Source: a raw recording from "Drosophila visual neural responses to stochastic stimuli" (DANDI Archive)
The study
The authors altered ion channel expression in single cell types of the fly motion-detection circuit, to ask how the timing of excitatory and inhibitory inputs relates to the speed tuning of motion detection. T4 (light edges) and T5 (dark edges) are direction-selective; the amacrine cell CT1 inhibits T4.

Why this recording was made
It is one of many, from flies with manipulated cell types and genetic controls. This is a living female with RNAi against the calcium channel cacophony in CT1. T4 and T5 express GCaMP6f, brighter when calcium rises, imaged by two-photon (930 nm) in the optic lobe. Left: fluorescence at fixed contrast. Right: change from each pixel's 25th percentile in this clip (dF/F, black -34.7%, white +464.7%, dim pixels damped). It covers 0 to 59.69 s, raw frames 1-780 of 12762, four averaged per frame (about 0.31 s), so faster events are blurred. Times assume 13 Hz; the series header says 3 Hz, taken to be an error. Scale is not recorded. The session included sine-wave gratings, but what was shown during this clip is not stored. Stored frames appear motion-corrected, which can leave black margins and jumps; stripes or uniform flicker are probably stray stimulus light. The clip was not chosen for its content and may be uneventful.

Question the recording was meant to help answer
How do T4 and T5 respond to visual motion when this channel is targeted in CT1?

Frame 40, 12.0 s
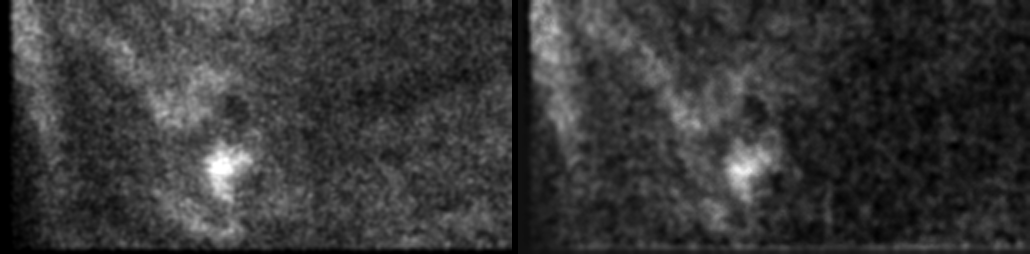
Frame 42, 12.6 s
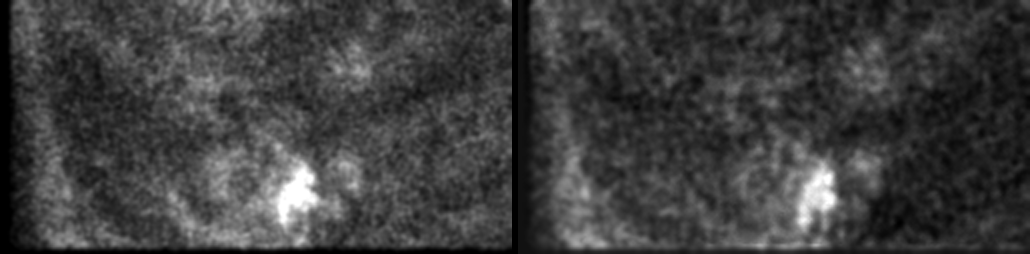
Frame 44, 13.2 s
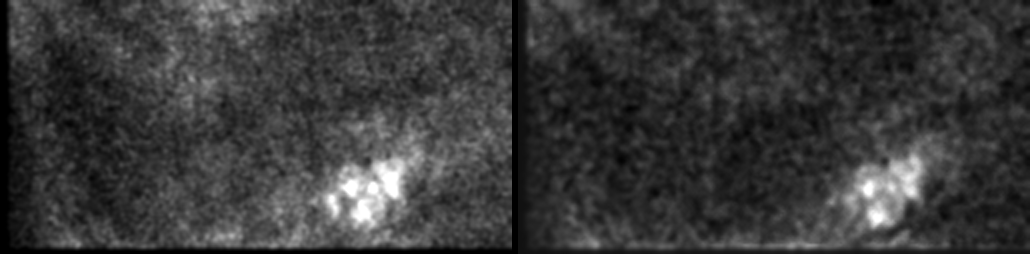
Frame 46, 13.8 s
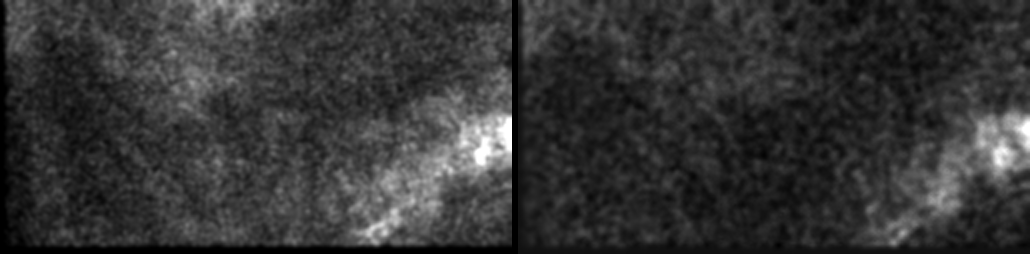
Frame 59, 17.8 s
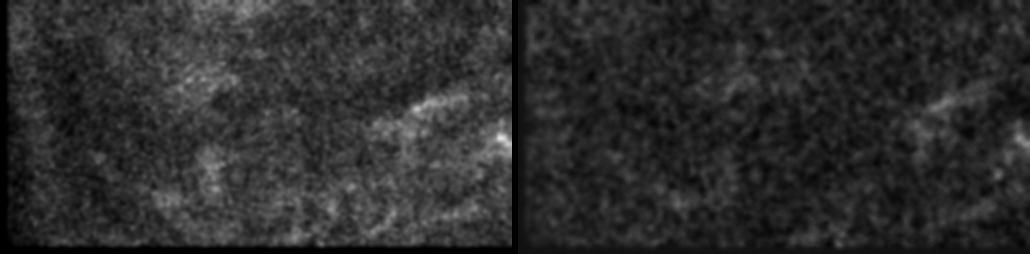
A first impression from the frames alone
The hooked process follows the start of each bright epoch, not the position of the moving edge. Seen: the hook lights at about 9.2, 33.2 and 57.5 s, each time as the background begins to rise. The sweeps it accompanies run in opposite directions. Sweep 1 passes the imaged tissue at 11.4-13.8 s, about 2 s after the hook. Sweep 3 passes at 32.9-35.4 s, together with the hook. Inference: a retinotopic process should respond at mirrored times for opposite directions. With a 24 s offset, a process active at 9.2 s in the forward sweep should be active near 37.5 s in the reversed one, but it lights at 33.2 s. The hook therefore may not belong to the local retinotopic map seen in the strips. It could report bright onset, flicker or wide-field change, be a neurite of cells whose receptive fields lie elsewhere, or come into focus through a stimulus-evoked movement. The notes call it an ON-pathway member but do not notice this mismatch.

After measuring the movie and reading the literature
Hooked fly neurite follows light-sweep start, not edge position
In one of six flies, a thin hooked nerve fibre brightened just after the start of all three inferred light sweeps (two directions, one seen twice) instead of in the mirrored order shown by the visual map around it, but two fibres lying too close to separate could still explain it.

Three tests that would settle this cannot be run here: a full-field flash, many repeats with the stimulus log, and a marker blind to calcium. What follows is one fibre in one of six flies, seen in two directions.

T4 and T5 cells map visual space, so an edge reversing its direction should activate tissue in the opposite order. It does: the strip is swept left to right at 12.3-13.9 s and back at 33.2-34.8 s, and the two peak times add to about 47 s. All five other flies give sums near 46-47 s.

The hooked fibre does not fit. It lights in 3 of 3 light epochs, with half-rises at 9.09, 33.30 and 57.40 s, each within 0.4 s of the first whole-field rise, and in 0 of 2 dark epochs. Its half-rises sum to 42.4 s. At the mirrored time its signal is at noise (6.1, sd 5.3). The test can find mirroring: in two controls, early patches at 9.2 and 10.2 s return at 37.2 and 36.9 s. So the observation stands, with one correction: the third lighting repeats the first direction.

Is it one fibre? After correcting for tissue movement, the arm lies within about 1 px of the same place in both directions, which is the noise of the measurement, with the same width. Fibres closer than that cannot be told apart. Against a single source, the arm weakens before the tip in the first epoch but not in the others, and the late first-epoch shape matches poorly (r 0.50). The reverse event also overlaps in time with the local sweep. Chiasm bundles do hold neurites of several columns, T4 cell-body fibres among them, and each T4 should answer one direction only. I therefore rate onset-locked ON signalling (43%) and unresolved neighbouring fibres (42%) as about equal.

Sideways movement does not create the hook, since tissue is nearly still in two of its three lightings. A focus change is not excluded. Averaging to 0.31 s cannot produce a mismatch of 3-4 s, but limits how equal the phases can be called. The short excerpt limits the count.

CT1 is not implicated: 0 of 2 other CT1-RNAi flies show such a fibre, and the nearest partial parallel is in a control. The closest opened paper reports T4 cells that respond to light onset once C2 or C3 is blocked. Only the timing of this one fibre is left as new. The source paper could not be opened, and edges and directions are inferred from the responses because no log is stored.

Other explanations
A. Two or more T4 fibres of different columns and direction subtypes, unresolved side by side; about 42%. For: direction-selective cells should each answer one direction, so failure to mirror is not proof; chiasm bundles hold neurites of several columns, including T4 cell-body fibres (PMC6797552); different arm and tip decay in epoch 1; the reverse event falls within the local sweep. Against: no ridge offset beyond about 1 px and equal phase by coincidence. Fibres closer than the resolution would pass the ridge test.

B. Axial movement bringing the fibre into focus; about 8%. For: tissue shifts about 4 px in epoch 2; no red marker. Against: under 1 px in epochs 1 and 3, where the hook also lights.

C. A retinotopic non-directional ON cell; about 5%. Against: it must mirror, and the mirror window is empty.

D. Stray light; about 2%. Against: sharp fibre shape that ends while the background stays high.

Data handling: the 0.31 s averaging cannot create a fibre or remove a 3-4 s mirror mismatch, but it limits phase equality to about one frame. Motion correction and the single imaging plane could hide or reveal a fibre (rival B). The 60 s excerpt limits the count to two directions. The dF/F baseline cannot explain it, since the hook is visible in raw fluorescence.

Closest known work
Nearest: PMC13211874 (opened, passages). T4 and T5 terminals hardly respond to full-field flashes in controls, but T4 respond strongly to light onset when C2 or C3 inhibition is blocked; C2 and C3 themselves are ON-selective and non-directional. Same: ON-onset response under altered inhibition. Different: other cell type, lobula plate terminals, real flashes. Left as new: only the same-phase timing of one hooked tract fibre in one fly.
PMC6797552 (opened, passages): second-chiasm bundles hold neurites of several columns, including T4 cell-body fibres. Anatomy only; supports rival A.
PMC5582866 (opened, passages): T4/T5 subtypes have local receptive fields with preferred-direction enhancement and null-direction suppression. No onset-locked fibre.
PMC8371135 (abstract only): CT1 gives ON information to T5.
PMC5047565 (abstract only): lobula plate direction map.

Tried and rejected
Per-pixel peak time over the whole sweep as hook timing: a second band crosses the hook at 11.7 s and shifts the peak. The 3-5 px hook offset as proof of two fibres: static tissue moves nearly equally. Third epoch as a third direction: it repeats the first. A straight-line fit of peak times over all pixels: slope 0.05, r 0.04, spoiled by outliers; column-wise timing used instead. Automated same-phase blobs elsewhere: mostly overlap local sweeps. The lower oblique fibre and the bottom-edge spot in this movie also light early, but the first follows the sweep too and the second touches the black margin. Single-frame registration was too noisy to use (r about 0.4-0.5).

